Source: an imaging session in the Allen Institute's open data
# One familiar picture keeps VIP interneurons nearly silent, even during running

VIP interneurons in visual cortex are best known for switching on when a mouse runs. In this mouse, how strongly they did so depended on which picture was being flashed. With one of eight well-learned photographs, the cells of the running animal were five times as active as with another. That second picture held them almost at their resting level while the mouse ran at more than 20 cm/s. Most of the activity fell in the grey gaps between flashes, so each picture's influence outlasted its time on the screen.

The cells also had far more range than an hour of familiar pictures revealed. When the flashes ended, their activity rose more than fourfold with no increase in running or pupil size. A film then woke cells that had been nearly silent throughout.

## The circuit and the experiment

VIP cells, named for the vasoactive intestinal peptide they make, are inhibitory neurons that mainly target other inhibitory neurons, the somatostatin (SST) cells. SST cells inhibit pyramidal cells and also inhibit VIP cells in return (Pfeffer et al., 2013). Running excites VIP cells, partly through acetylcholine (Fu et al., 2014), whereas high-contrast patterns tend to suppress them (Millman et al., 2020). Their activity is thought to help set how strongly the local circuit amplifies its input, although the simple account in which running silences SST cells fails during visual stimulation (Pakan et al., 2016).

This Allen Institute session followed 27 VIP cells, 175 µm deep in layer 2/3 of primary visual cortex, in a five-month-old female mouse. She had learned to lick for water when a repeating picture changed, and had seen these eight pictures in 16 earlier sessions. This was her first passive session with them, with the spout withdrawn and no reward.

For an hour, a picture appeared for 250 ms every 750 ms, with grey in between. The picture changed 354 times, and 224 flashes were left out. Five minutes of grey came before and after, followed by ten showings of a 30-second film. The mouse ran for 70% of the picture hour.

Activity below means the rise in fluorescence of the calcium indicator GCaMP6f above each cell's quiet baseline (% ΔF/F), averaged over cells unless stated otherwise. During a long rest this average was about 2.5%, which is effectively the floor. A little screen light reached the detector; it confirmed the stimulus timing and was removed from this measure along with the background glow. Inferred firing is estimated from sharp rises in fluorescence and gives better timing, but one exceptionally active cell supplied 64% of it during the pictures. Only VIP cells were recorded, so every mechanism proposed here is an inference.

## 1. The cells largely agree on the best and the worst picture

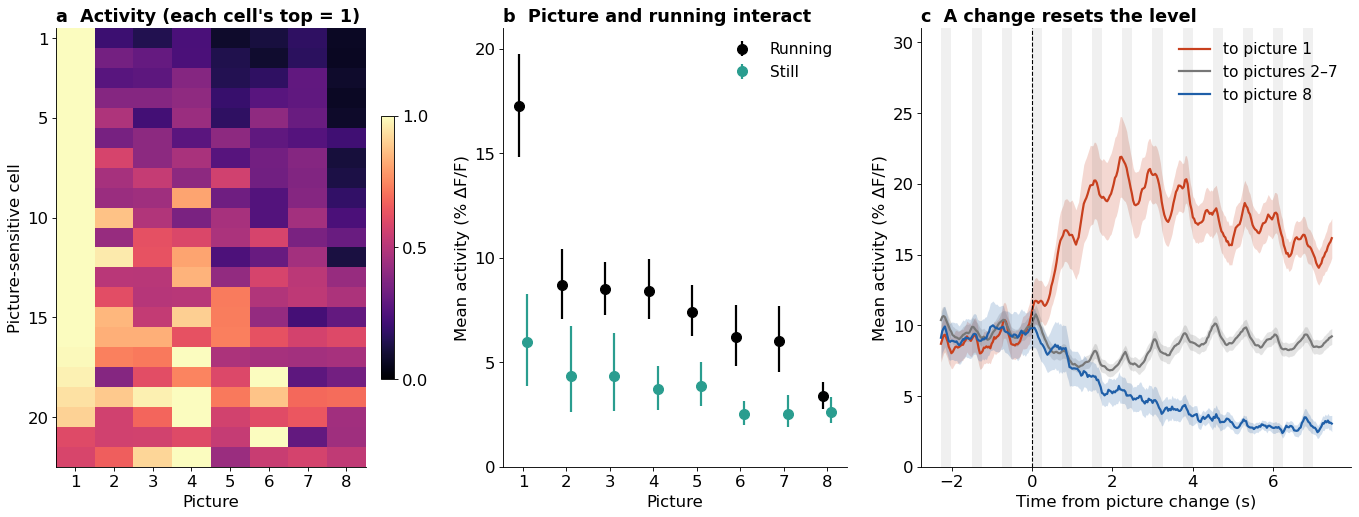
*Pictures are numbered by the activity they produced. Bars in b are 95% intervals. In c, grey stripes mark flashes and coloured shading is the standard error. Panels a and c show running periods.*

During running, 22 of the 27 cells had activity levels that depended on the picture, and their preferences were much alike. Sixteen of the 22 were most active with picture 1, and 14 were least active with picture 8. The population averaged 17.3% with picture 1, 3.4% with picture 8, and 6.0% to 8.7% with the other six. Two very bright cells enlarge this fivefold contrast, but the median cell still showed a 2.9-fold difference.

The two extremes held their places in both halves of the hour, whereas the order of the middle six did not repeat. One shared pattern accounted for 68% of the variation in the sensitive cells' picture preferences. Behaviour did not explain it. The mouse averaged 23.5 cm/s with both extreme pictures, and neither pupil size nor horizontal gaze differed reliably among the eight.

A likely explanation is that neighbouring VIP cells pool much the same local input. A picture that strongly drives nearby SST cells would then hold them all down together. Local contrast could be the deciding feature, but the pictures themselves were not available to check, and shifts of gaze barely altered each picture's effect. Another patch of cortex might well rank the pictures differently.

## 2. Running raises activity only as far as the picture permits

Twenty cells were more active during running than during stillness, and two were very slightly less active. The population rose from 3.6% to 8.3%. Once the mouse was moving, her speed hardly mattered (rank correlation 0.03).

The size of this familiar effect depended on the picture. With picture 1, running raised activity from 6.0% to 17.3%. With picture 8, it raised activity only from 2.6% to 3.4%. The still values rest on just eight and nine stretches of those pictures.

Picture identity alone predicted 19% of the flash-to-flash variance in population activity on held-out data. Running and pupil size together predicted about 9%. Picture and state combined predicted about 30%, whether or not running was allowed a different effect for each picture.

Cells with a firing threshold, pushed upward by a state signal and held down by visual inhibition, would behave this way. So would cells in which running simply multiplies whatever the picture allows. Running scaled inferred firing by a similar factor for picture 1 and the middle six, and picture 8 left almost nothing to multiply. Either way, the disinhibition that running delivers probably varies with the scene, within seconds.

## 3. The cells fire in the gaps and barely register a change

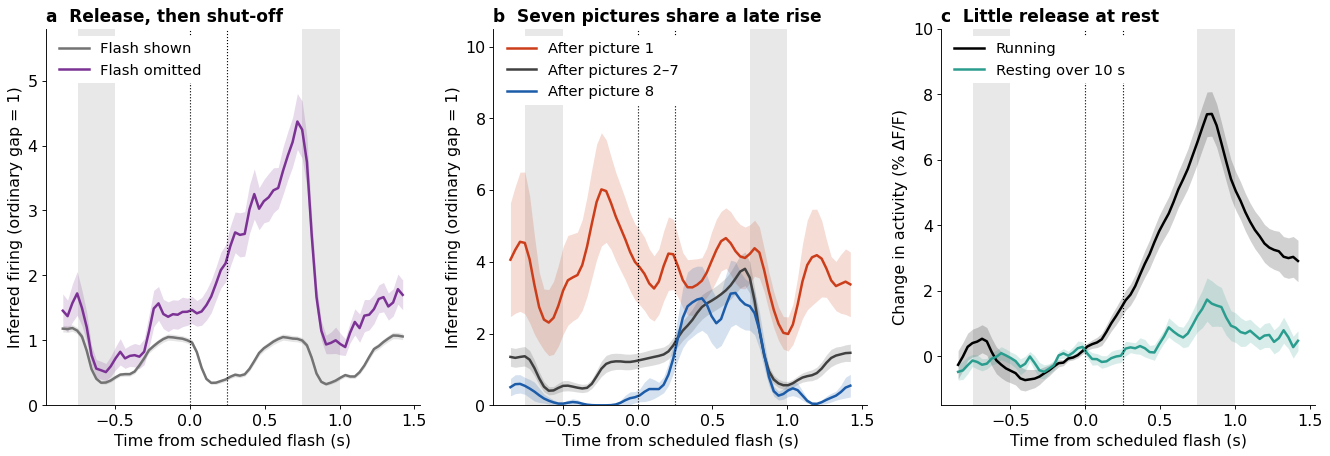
*Grey bands are flashes, and dotted lines bracket the flash that was either shown or omitted. Panels b and c show omissions only, in b during running. Shading is the standard error.*

Familiar pictures are known to suppress VIP cells, which then ramp up between flashes (Garrett et al., 2020). Here inferred firing began to fall about 65 ms after picture onset and, from 100 to 300 ms, averaged 36% of its level in the gap. It had largely recovered about 250 ms after the picture disappeared. About a dozen cells were reliably suppressed by flashes, and only a few were weakly excited.

Even picture 1 suppressed the cells while it was on the screen, cutting firing to a third of its gap level, just as the middle pictures did. It left more firing in flash and gap alike. Inferred firing in the gaps after picture 1 was more than 20 times that after picture 8, which kept the cells almost silent through the entire half second of grey.

A change of picture, the event that used to earn water, produced only a brief extra rise of about 0.6 percentage points, too faint to appear in inferred firing. The mouse did not reliably slow down or dilate her pupil. The population then moved toward the new picture's level, within about two seconds for picture 1 and about four for picture 8. The slow decay of the calcium signal accounts for part of that lag.

With the six middle pictures there was a slower adjustment. Firing during the second to fourth flashes was about half of what it became from the sixth flash onward. Inhibition that weakens as a picture repeats would explain this, although growing anticipation of the next change could do so too. The two extreme pictures showed no such recovery.

## 4. A missing flash releases the cells, even after the most suppressive picture

When a flash was omitted, 19 cells increased their activity and none reliably decreased it. Inferred firing climbed to 3.7 times the ordinary gap level (about six times without the most active cell), or 2.8 times the level just beforehand on the same trials. The next picture cut it off within about 100 ms. Population fluorescence rose by 5.8 percentage points, and the median responsive cell by 3.1. The response needed no reward, was not accompanied by a change in speed, and persisted on trials without eye movements.

It depended on state. The rise was 5.8 points during running (157 omissions), 4.0 in brief pauses (19) and 1.0 after more than ten seconds of rest (19, mostly from one long rest). Across omissions, it tracked pupil size (rank correlation 0.34) and hardly tracked speed (0.07). During running it doubled, from 3.6 points in the first third of the hour to 7.1 in the last. The pupil widened meanwhile, so arousal and elapsed time cannot be told apart. Single responses were erratic, with only 38% exceeding what 95% of ordinary flashes produced.

Is this a signal of violated expectation, or recovery from suppression? Picture 1 suggests recovery: firing resumed 150 to 200 ms into the grey, before any flash was due, and an omission added little. After picture 8, firing resumed only about 750 ms into the grey, or 250 ms after the flash was due. After the middle six, it recovered to a low plateau in the ordinary gap, then climbed about threefold, starting at much the same time as after picture 8. Late in the omission the two extreme pictures differed less than twofold, compared with more than twentyfold in ordinary gaps.

The late rise shared by seven pictures would suit either an error signal or a slow inhibition that wears off on a fixed schedule. With a fixed rhythm, time since the last picture and time since the expected one cannot be separated. Electrical recordings in the same task favour recovery for visual cortex as a whole, where firing ramps through an omission without a break (Nitzan and Buzsáki, 2025).

## 5. The same grey screen is far more effective after the pictures than before

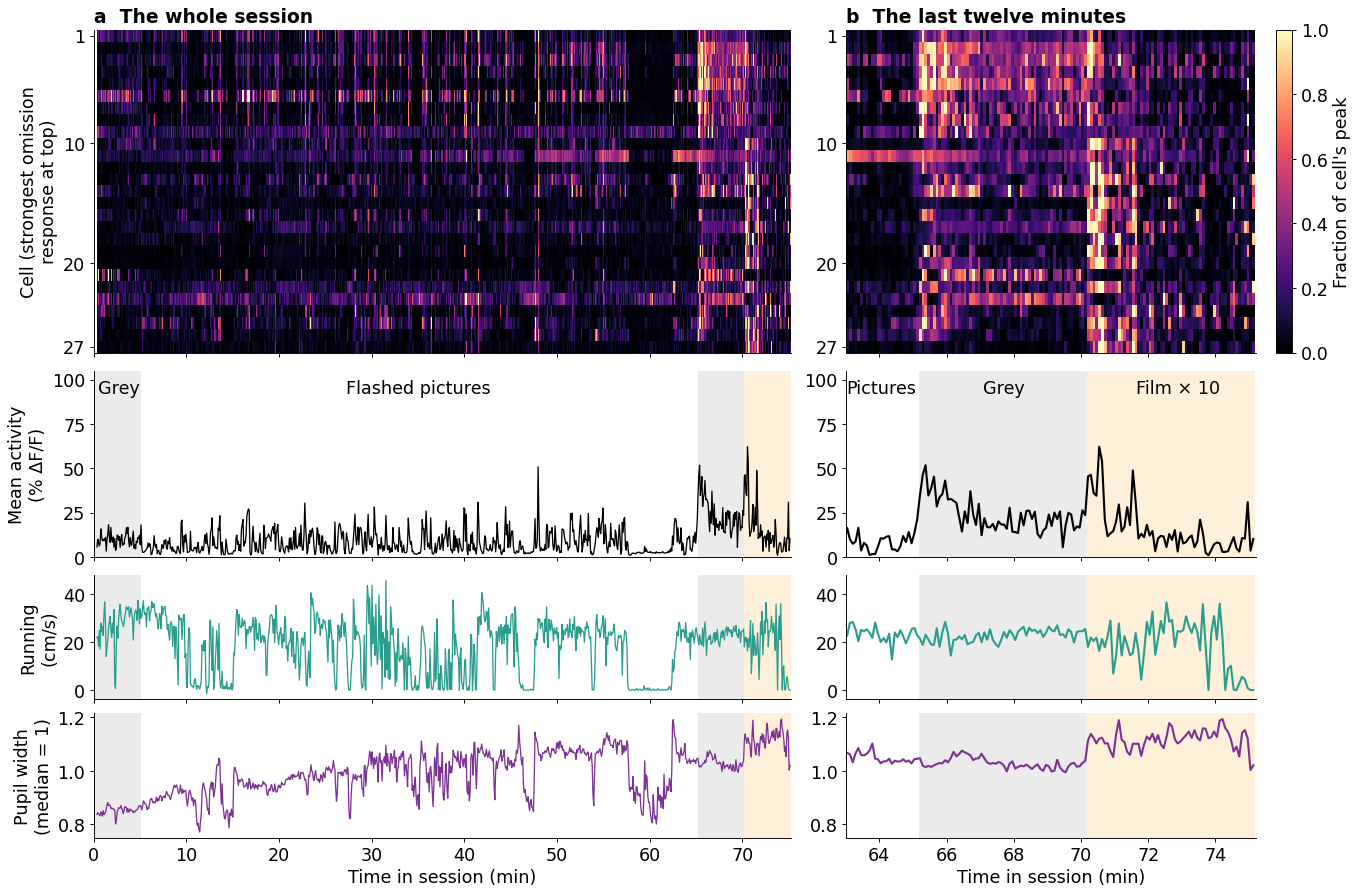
*Each row at the top is one cell, scaled to its own peak, in five-second steps. The two late surges occur without a matching rise in running.*

The end of the picture hour amounted to an omission lasting five minutes. Activity climbed within about two seconds of the last flash. It averaged 38% over the first minute of grey, against 8.3% over the last two minutes of pictures, and all 27 cells rose. Running stayed much the same (23 cm/s before, 21 after), and the pupil narrowed by 2%. Activity then settled near 20% and was still there in the fifth minute.

Removing the pictures is not a complete explanation. The identical grey screen at the start of the session produced only 9.7%, against 23.9% for the closing grey, even though the mouse ran faster at the start. Twenty-six cells were more active in the closing period, by a median factor of 3.3.

One possibility is that an hour of repeated suppression leaves the cells more excitable, or leaves their inhibitors fatigued. The partial decline over the first two minutes fits such an after-effect. Another is that arousal built up through the session and the pictures masked its effect: the pupil was about 20% wider in the closing grey than in the opening one. A slow shift in focus also affects this hour-long comparison, though it cannot produce the abrupt step when the flashes stopped. The transition happened only once, so its cause remains open.

## 6. A film recruits the quiet cells, then quickly loses its hold

The first showing of the film drove the population to 47%, and the pupil widened by about 10%. Twenty-one cells were more active than in any half minute of the picture hour. Nine cells with negligible omission responses, each under one percentage point, rose to more than five times their average for that hour. One went from 1.6% to 19%.

A cell's omission response did not reliably predict its film response (rank correlation −0.30, after scaling for each cell's variability). It did predict its response to the closing grey (about 0.7). Many cells that looked inactive for an hour were therefore capable of strong responses, and the familiar pictures had simply failed to engage them.

The film's effect faded fast. Activity was 18% on the second showing, 26% on the third, and averaged 9.8% over the fourth to eighth, after which the mouse mostly stopped running. Twenty-six cells declined, by a median factor of 4.7. Over the same span, running rose from 20 to 24 cm/s and the pupil stayed equally wide, so falling arousal, as these measures report it, does not explain the loss. Most cells (24) kept some locking to particular moments of the film, but it was weak, with a median correlation of 0.16 between showings.

Novel pictures are known to excite VIP cells where familiar ones suppress them (Garrett et al., 2020). This mouse had probably seen the film in earlier imaging sessions. The surge may therefore reflect a stimulus that is new to the current context, an advantage that wears off in about 90 seconds. A burst of arousal at the film's onset, ordinary sensory adaptation, or carry-over from the preceding grey could also contribute.

## 7. A few cells report the level, but many are needed to name the picture

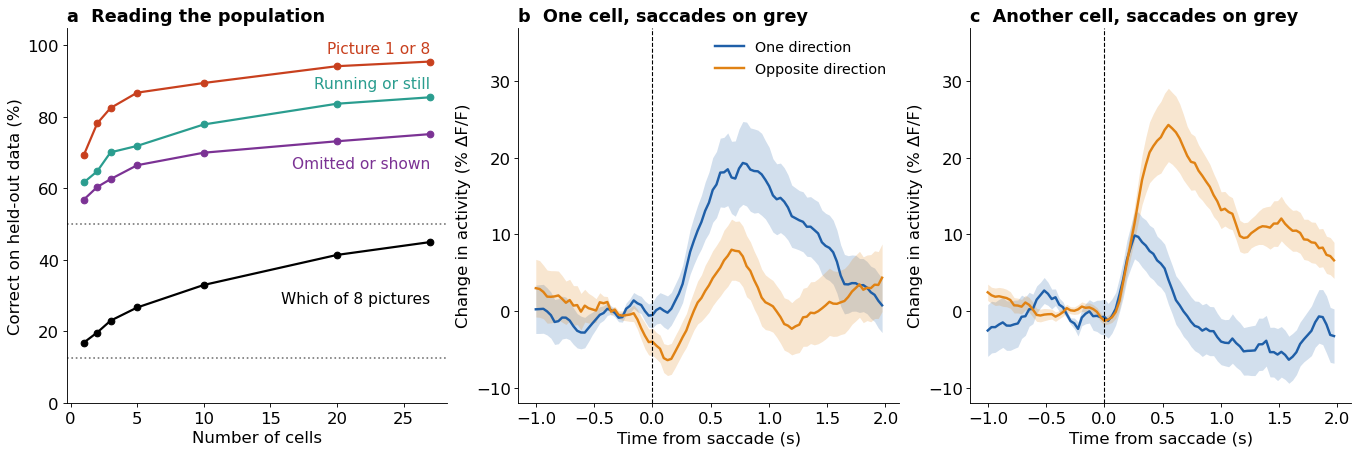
*In a, dotted lines mark chance for two and for eight alternatives. Panels b and c show two example cells, with standard errors.*

During running, once a picture had repeated a few times, activity in a single grey gap revealed which one it was. One randomly chosen cell distinguished picture 1 from picture 8 with 69% accuracy on held-out data, five cells reached 87%, and all 27 reached about 95%. The best single cell managed 91%.

Naming one picture out of eight was harder. Against a chance level of 12.5%, one cell gave 17%, ten gave 33% and all 27 gave 45%, with accuracy still rising. The signal built up over several flashes: in the first gap after a change, all 27 gave only 18%. The population average alone gave 25% for repeated pictures, so the cells carry individual preferences on top of their shared ones. Speed, pupil, gaze and brain movement together performed at chance. When the mouse was still, accuracy fell to 16%, compared with 36% for an equal amount of running data.

The full population told running from stillness with about 85% accuracy, perhaps helped by small shifts in focus, and omitted from shown flashes with 75%. For omissions, the simple average did almost as well (72%). These results suggest a largely common signal with some finer structure, available mainly in the active animal. They do not demonstrate a memory of the picture, since calcium signals outlast spikes and recovery from inhibition would leave the same trace.

## 8. Some cells fire after eye movements across a blank screen

The mouse made about 18 rapid horizontal eye movements, or saccades, per minute. Around the 148 saccades made on the grey screen, six cells increased both fluorescence and inferred firing, starting roughly 100 to 300 ms after the eye moved. Their fluorescence rose by 4 to 45 percentage points, and the responses survived allowance for running and brain movement. Nearly all of this came from the closing grey; in the opening grey, only one of them rose by more than 3 points. Five responded reliably to one direction and one to the other, although only two showed a reliable difference between directions. All six were among the eight strongest omission responders, which may partly reflect their clear signals.

Visual cortex receives a non-visual, direction-specific saccade signal from the pulvinar nucleus of the thalamus (Miura and Scanziani, 2022), and these cells may share in it. Movement of the screen's edges across the retina, or the changes of pace that accompanied these saccades, could also be responsible.

Many more cells appeared to respond to saccades during the pictures, but much of that was probably mechanical. The immediate brightness changes matched the way each cell responded to slow drift in focus (rank correlation 0.85). Omission responses showed no such match (−0.09).

## What this suggests about the circuit

In this one patch of cortex, VIP activity depended jointly on the animal's state, the picture last seen and the recent history of stimulation. The simplest working model is that arousal supplies the drive, and each familiar picture applies a brake of its own strength. Gaps and omissions let the brake wear off. That model covers the picture preferences and the conditional effect of running, though it leaves open whether expectation adds to the omission response. It needs a slower process to explain the growth of that response and the closing grey, and perhaps a rapidly fading input to explain the film.

If SST cells supply the brake, those in the same patch should show the opposite preferences, responding least to picture 1 and most strongly or for longest to the picture that kept these VIP cells quiet.

